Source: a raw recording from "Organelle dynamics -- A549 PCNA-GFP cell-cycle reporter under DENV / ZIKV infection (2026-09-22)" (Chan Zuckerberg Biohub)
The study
Live A549 human lung adenocarcinoma cells, endogenously tagged with PCNA-GFP, were left uninfected or infected with Dengue or Zika virus at MOI 5 (70,000 cells seeded per well) and imaged in 3D on the mantis correlative label-free and light-sheet microscope. The collection has 28 fields for each condition.

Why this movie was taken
It is one field of the uninfected control, well C2, for comparison with the infected wells. Left panel: PCNA-GFP fluorescence (white), a reporter of DNA replication foci in S phase. Right panel: label-free phase of the same field, one plane. 91 frames, 30 min apart, from 3 h to 48 h after the other wells were infected; 0.227 µm per pixel. The fluorescence is a projection that may not span the cells' whole depth, reduced in size and shown at fixed contrast with gamma 0.55, so the brightest parts can saturate. Bleaching, drift and focus were not corrected. No channel reports infection. Fields of one well can overlap and are not independent replicates. The field was not chosen for what it shows and may be uneventful.

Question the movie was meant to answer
How do the PCNA signal and the appearance of uninfected cells behave over about two days?

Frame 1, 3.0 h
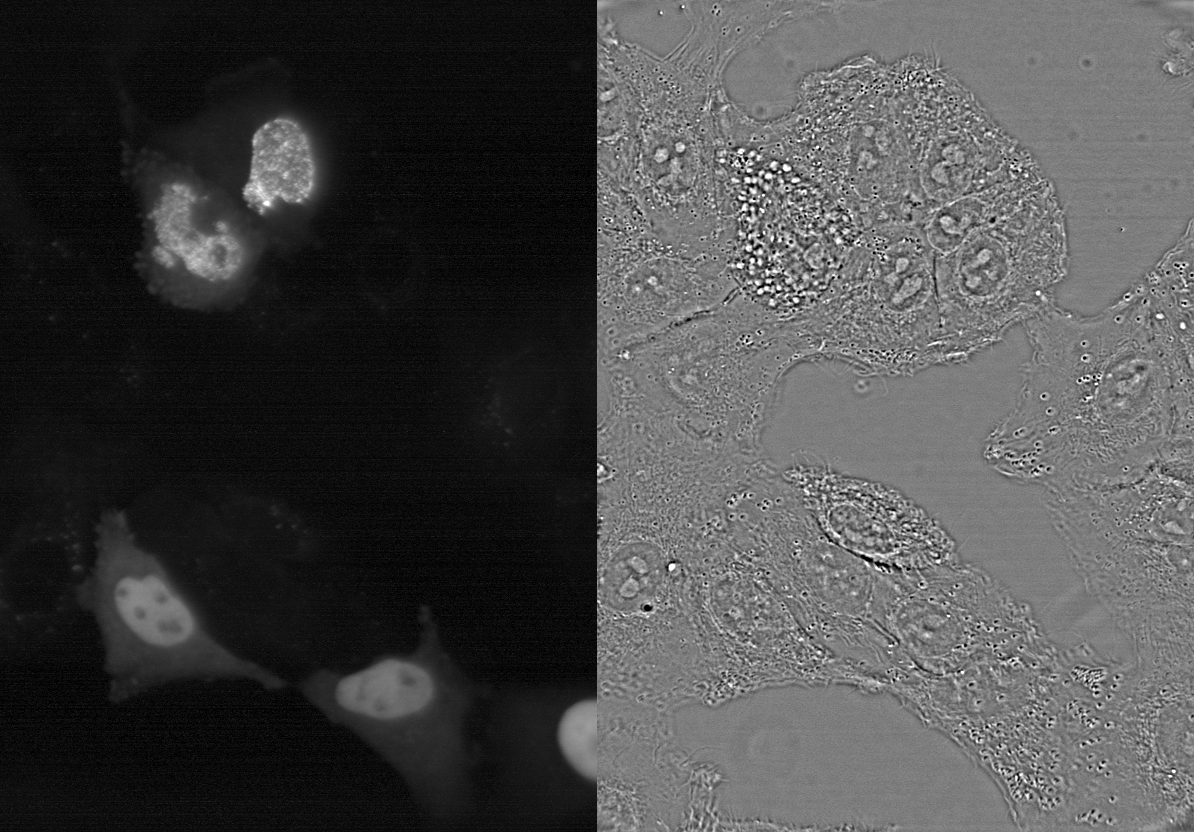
These are A549 lung adenocarcinoma cells, an epithelial line growing as flat, partly joined islands with open substrate between them. PCNA is the ring-shaped clamp that holds DNA polymerase on its template. In G1 and G2 it is mostly dissolved in the nucleoplasm and kept out of nucleoli; in S phase it gathers at replication sites, first as many fine foci, later as fewer, larger ones. This uninfected well shows how the reporter and cells behave without virus, the baseline for judging Dengue and Zika effects.

The cells are mostly spread and interphase, with nuclei and nucleoli distinct in phase. Only about five show clear PCNA-GFP although many more nuclei are present, so tagging or expression is probably uneven, and a dark nucleus cannot be staged. Two neighbouring cells and a third at the field edge carry smooth nuclear signal; the two fully in view have clear nucleolar holes and faint cytoplasmic signal, consistent with G1 or G2. In the upper island, one nucleus is densely speckled, probably in S phase. Its neighbour, packed with refractile vesicles or vacuoles, has clumped, irregular signal; replication is possible, but so is a nucleus deformed or stressed by that cargo. Even without virus, then, one cell already looks abnormal.

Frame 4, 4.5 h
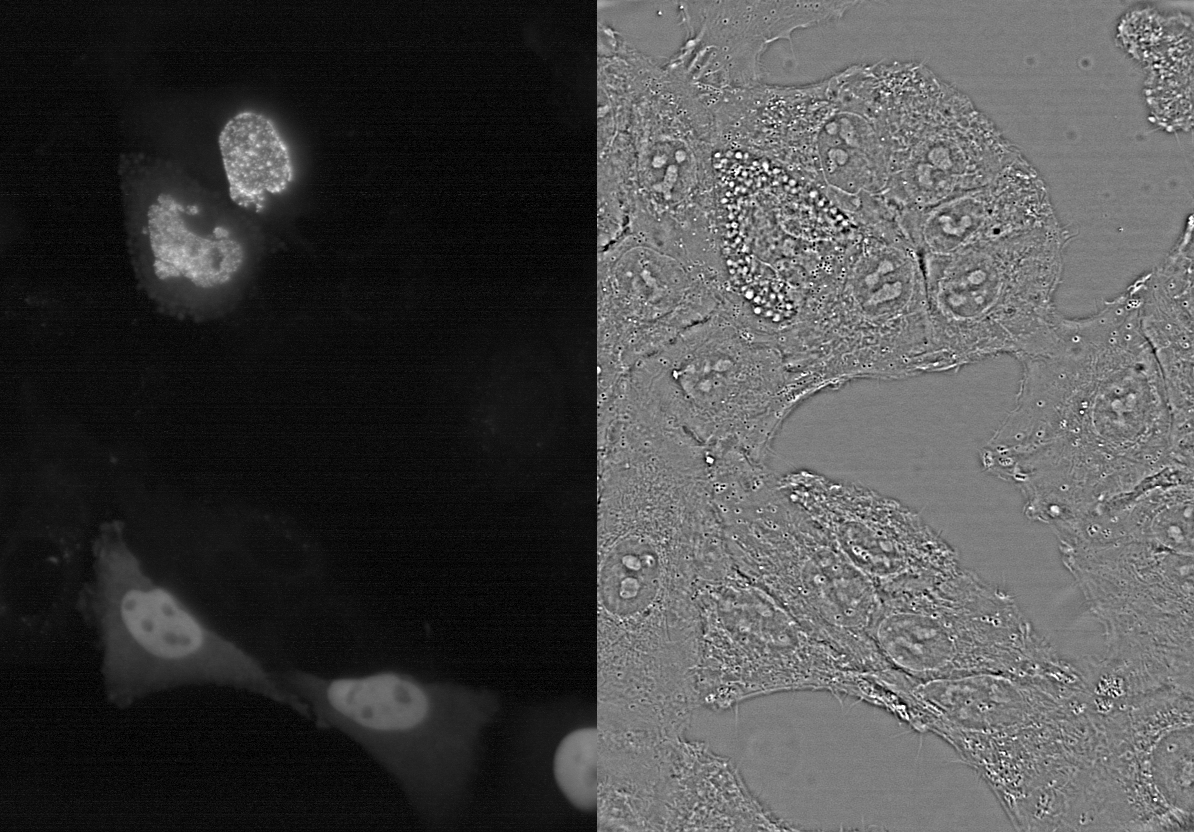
The speckled nucleus in the upper island is very probably moving on through S phase. Its PCNA-GFP foci have become more distinct against a dimmer nucleoplasm, and by 4.0 h some line one side of the nuclear edge. In other cells this shift marks early-to-mid S phase, when replication moves from euchromatin toward the heterochromatin under the envelope. A small focus change could sharpen spots too, but would not obviously add the rim. The small lobe at one end of this nucleus persists.

The vesicle-filled neighbour keeps its deeply notched nucleus, with granular signal throughout, so the deformation is stable rather than rapid collapse; its vesicles now lie mostly toward the cell margin. The smooth nuclei gain no foci, as expected if they remain in G1 or G2, while one of these cells retracts a thin protrusion. A granular, rounded body, perhaps a poorly attached or dying cell, comes into view over open substrate.

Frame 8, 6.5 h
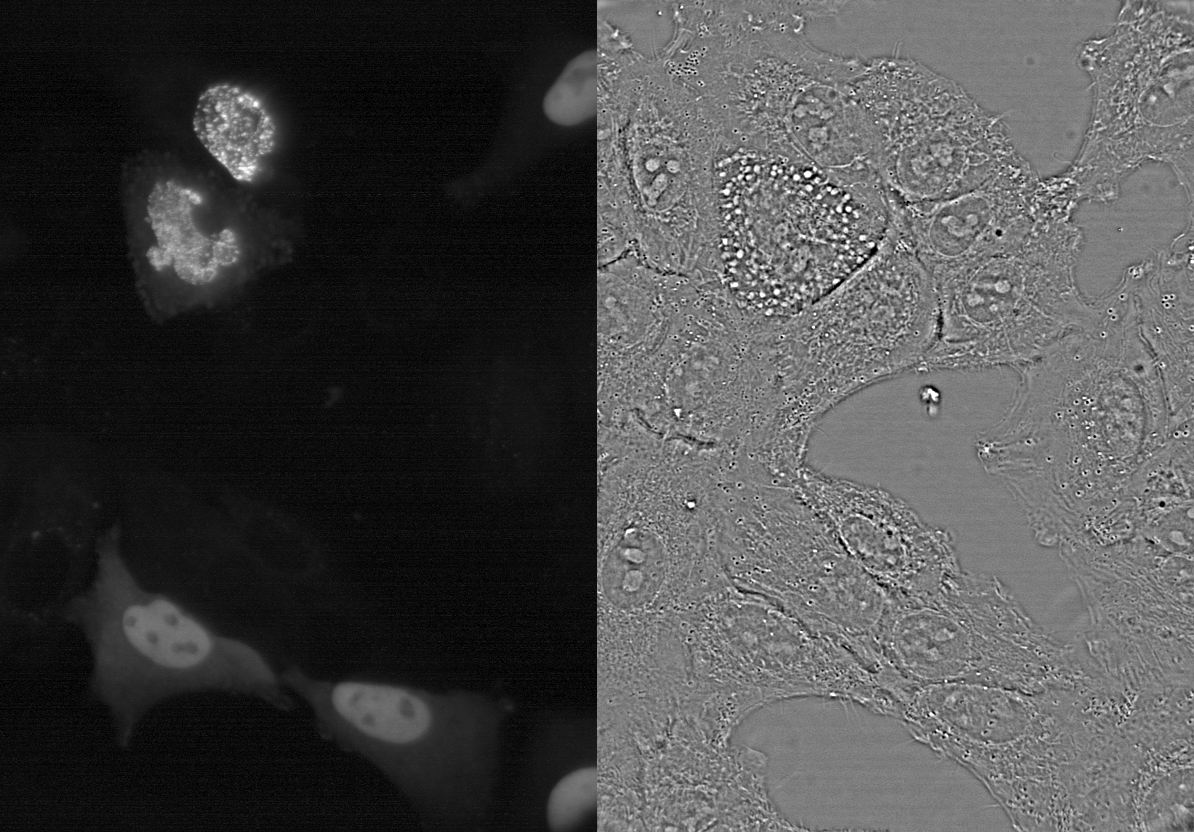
The replicating nucleus in the upper island continues through S phase, probably now in its middle to later part: PCNA-GFP collects in fewer, brighter foci against a darker nucleoplasm, and by 6.5 h some outline a dark interior region that may be a nucleolus. In HeLa cells, perinucleolar and then peripheral foci mark mid S, before late S (PMC3447815). The nucleus also shifts away from its neighbour, and its small end lobe stays packed with some of the brightest foci.

The vesicle-filled cell's nucleus becomes more deeply indented and lobed. Its vesicles spread around the nucleus, perhaps pressing on it, although cytoskeletal pulling could do the same. Its clumped PCNA still does not prove replication.

I should correct the granular body: it seems to belong to, or ride on, a living cell that migrates in with a smooth PCNA-positive nucleus. By 6.0 h this cell's protrusion reaches the island, and the contact then broadens. The two lower smooth nuclei still form no foci.

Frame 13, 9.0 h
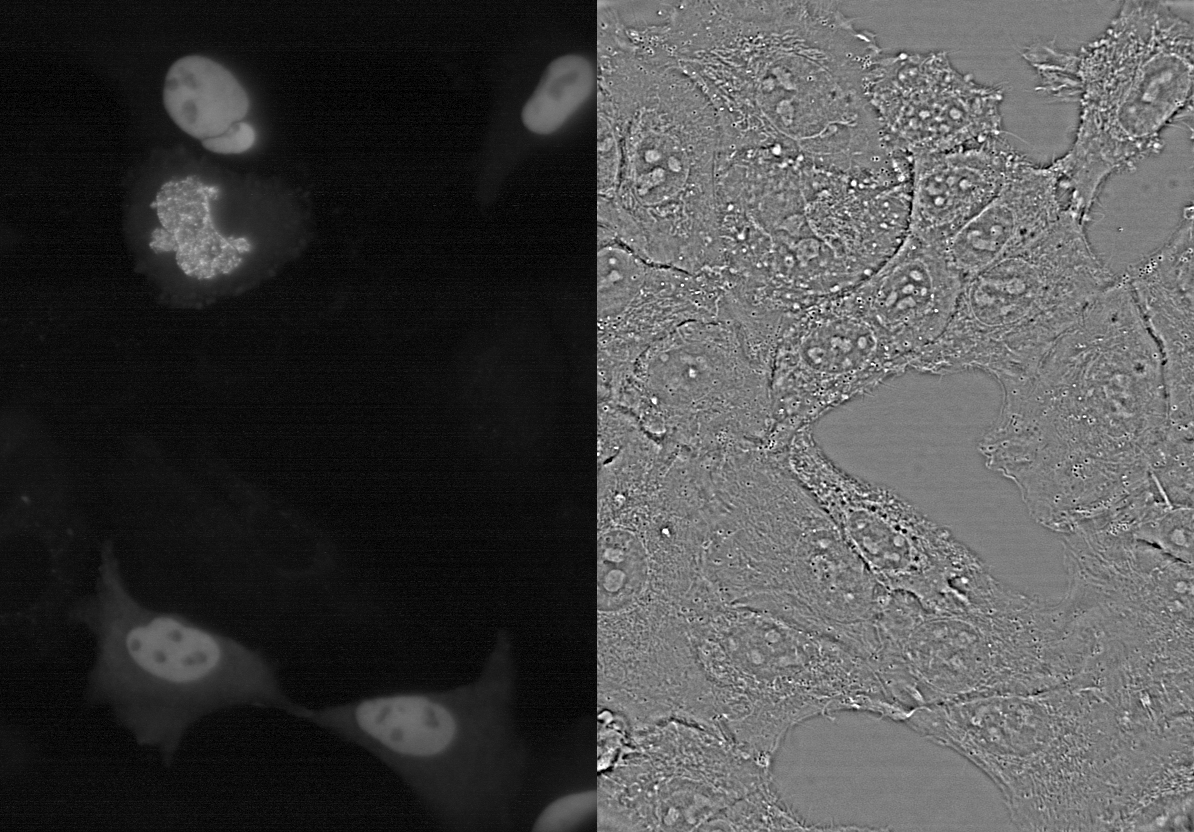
The cell with the speckled nucleus finishes S phase. Its PCNA-GFP gathers into fewer, larger foci through 7.5 h, the last bright ones clustering in the end lobe, and by 8.0 h, within one 30-minute step, turns smooth with clear nucleolar holes. As the last forks terminate, clamps are probably unloaded (by ATAD5 in other human cells) and PCNA redistributes through the nucleoplasm, so this is very likely G2 entry. The end lobe is now sharply outlined against the main nucleus, perhaps a nearly separate nuclear fragment.

The vesicle-filled cell does not follow: its nucleus stays notched and granular. Far fewer refractile vesicles appear in phase by 9.0 h, through clearance or movement out of the single plane.

Two PCNA-dark cells also divide. One beside the vesicle-filled cell is rounded at 7.0 h, another beside the open substrate at 8.0 h; retraction fibres anchor both, and each respreads as apparent daughters. Uninfected cells are therefore cycling here, although the reporter misses these two.

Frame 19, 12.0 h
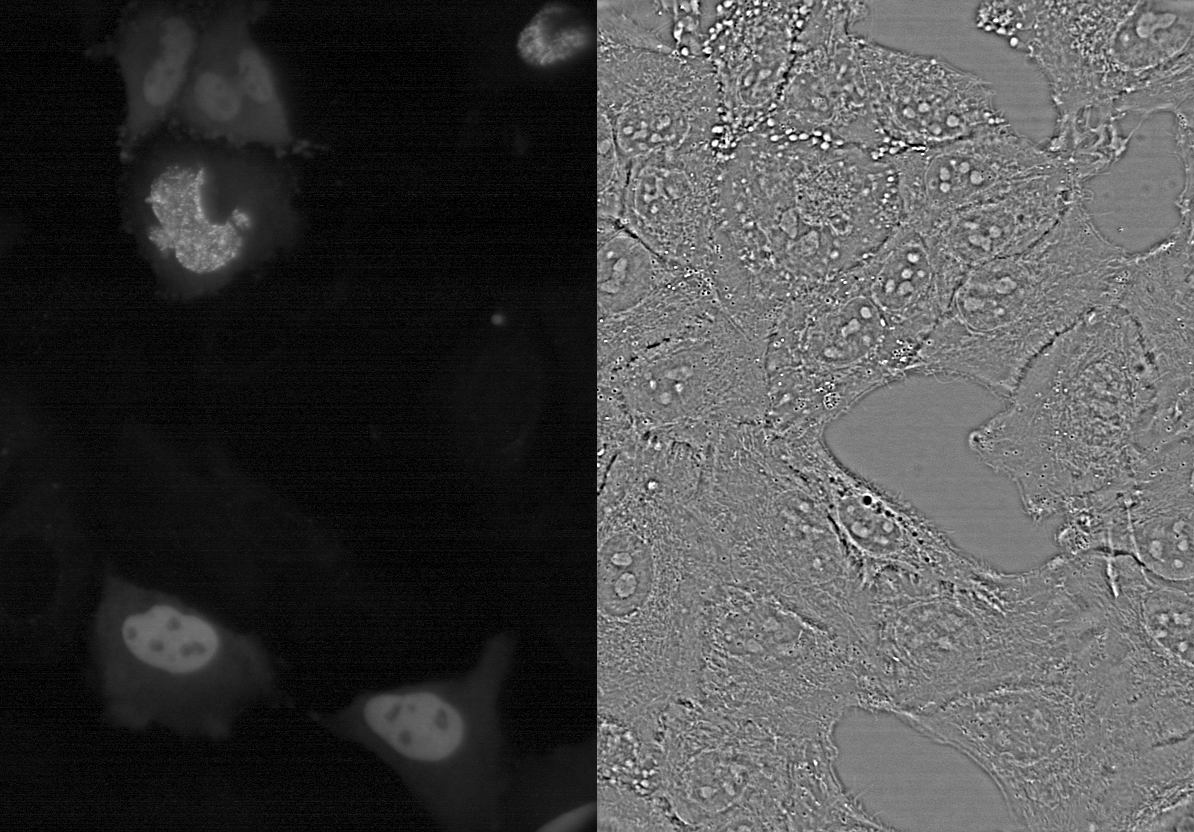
The cell that finished S phase now divides, strongly supporting my G2 call: it goes from smooth nuclear PCNA to a rounded mitotic cell at 10.5 h, a G2 of roughly 2 to 3 hours, similar to the 2 hours measured with a PCNA label in HeLa cells (PMC3447815). PCNA-GFP then fills the round cell evenly because the nuclear envelope has broken down. Two somewhat unequal round daughters appear at 11.0 h and flatten by 11.5 h. At 12.0 h they show three nuclear bodies, so one daughter may have a lobed or split nucleus, perhaps through missegregation linked to the mother's end lobe. Their nuclei are only modestly brighter than the cytoplasm, probably because PCNA re-import is incomplete and the pool has spread out in flattening cells.

The PCNA-positive cell at the field edge enters S phase: the part of its nucleus in view is smooth at 11.0 h and carries foci by 11.5 h. The vesicle-filled cell's notched nucleus stays granular, without normal S-phase progression. The two lower nuclei remain focus-free.

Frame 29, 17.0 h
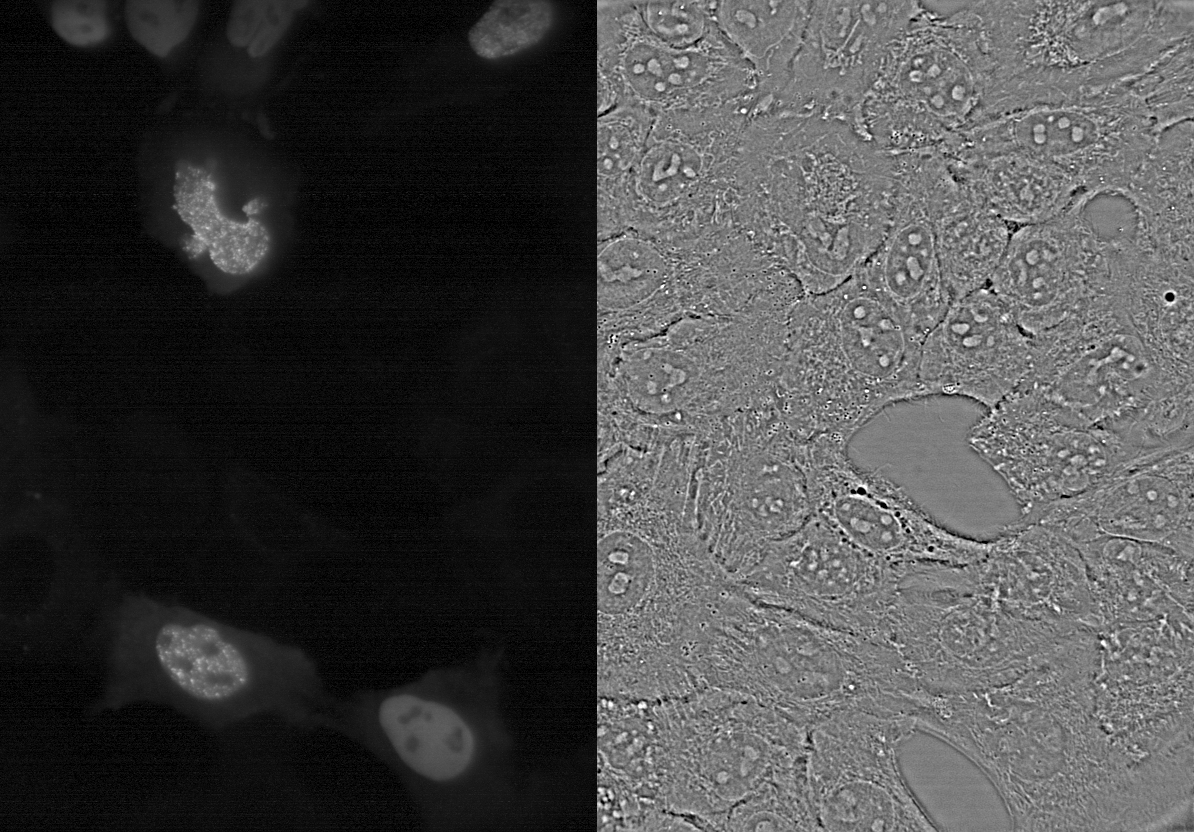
One of the two lower cells enters S phase: its PCNA-GFP is smooth through 16.5 h and gathered into distinct foci, against a dimmer nucleoplasm, by 17.0 h. Clamps are presumably being loaded as origins fire, so its long smooth period was very probably G1 rather than G2. Its neighbour remains smooth, so the two are not synchronous.

The vesicle-filled cell's nucleus becomes more constricted between lobes yet stays granular after 14 h. Slow or stalled replication, or PCNA held at damaged DNA, could explain this. The edge cell still has foci, as expected in S phase. In one recent daughter the two nuclear bodies now lie side by side and look joined at one end from about 14 h, so this is more likely one deeply cleft nucleus than two, though overlap in the projection could mimic a join.

Several weakly labelled cells round up for mitosis between 13.5 and 16.0 h, two becoming faintly fluorescent. I called such cells PCNA-dark; some may express little reporter, though autofluorescence is possible. Spreading and proliferation are narrowing the open gaps.

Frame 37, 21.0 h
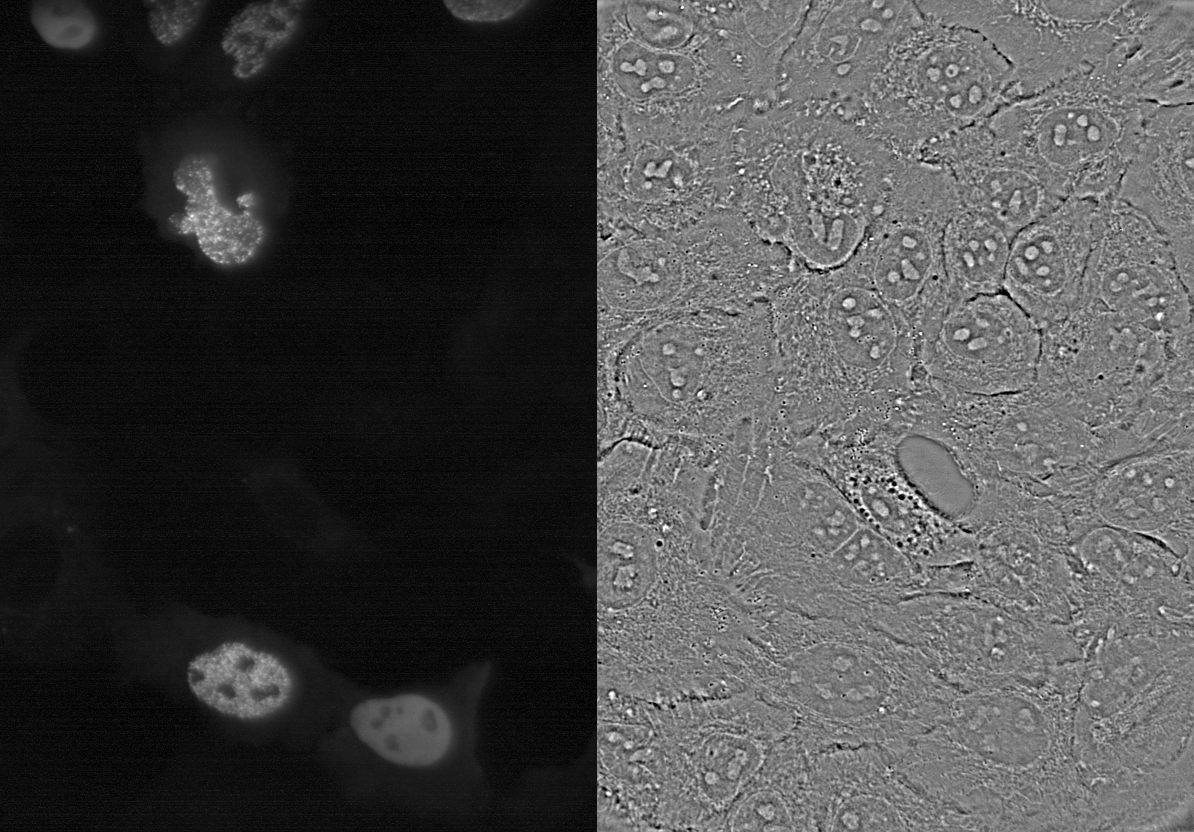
The lower cell that began replicating by 17.0 h is now well into S phase, very probably still early: its PCNA-GFP foci multiply until, by 20.5 h, they fill the nucleoplasm densely and spare only the nucleoli, as expected when many euchromatic origins fire. Its neighbour stays smooth, probably still in G1.

Both daughters of the upper cell, born by 11.0 h and followed at the upper edge since, also enter S phase, but not together. The cleft nucleus turns focal by 19.5 h, after a G1 of about 8.5 h, and both its lobes do so in the same frame, as expected of one nucleus or a shared cytoplasm; the sister follows by 21.0 h, after about 10 h. An abnormal nuclear shape thus did not block S entry.

The vesicle-filled cell's nucleus remains deeply notched, and its PCNA gathers into coarser, brighter spots, as a very slow S phase would produce, although repair foci are possible. Vesicles crowd around it again in phase, so their apparent loss at 9.0 h was probably movement out of plane.

Cells spread over the lower gap and shrink the central one. A cell bordering the latter accumulates vesicles; its faint signal is cytoplasmic with a dark nucleus, favouring autofluorescence over PCNA.

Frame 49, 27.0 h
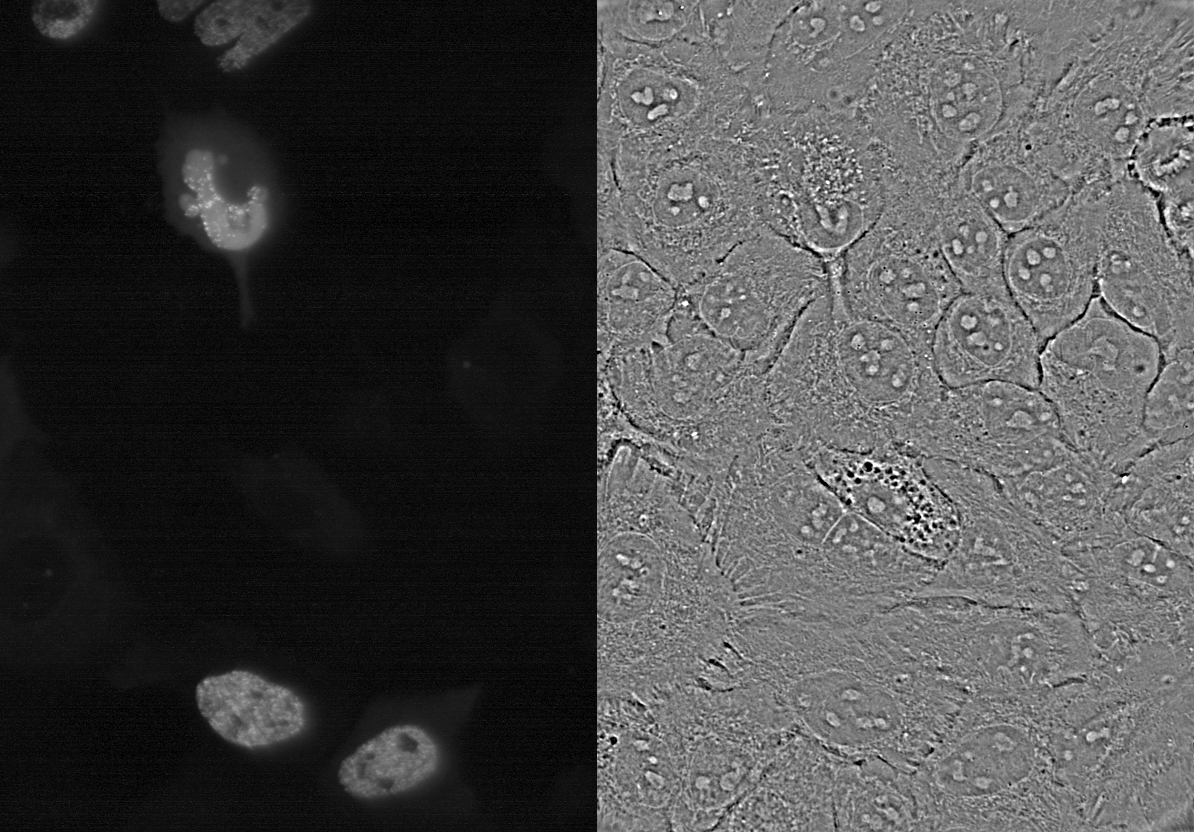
The second lower cell now enters S phase: its PCNA-GFP is smooth through 23.0 h and gathered into foci around clear nucleoli by 23.5 h, about 6.5 h after its neighbour. Its long smooth period was therefore very probably G1. The neighbour, roughly 10 h into S, keeps dense fine foci but has less distinct nucleolar holes; it has not visibly reached a late, coarse-focus pattern. The upper nucleus that was still smooth also becomes focal by 26.0 h.

The vesicle-filled cell's PCNA changes course: its spots are coarsest at about 23 h, and by 27.0 h fewer of them stand on a smoother nucleoplasm, especially in the lower lobe. Clamps may be unloading as slow replication or repair ends, but bright spots remain. Its body retracts, leaving a thin tether, and its cytoplasmic signal brightens, perhaps because the cell thickens or PCNA leaks out.

The central gap closes by 23.0 h as the vacuolated neighbour spreads in. Several weakly labelled cells round up at 25.0 and 27.0 h, probably for mitosis, so proliferation continues despite crowding.

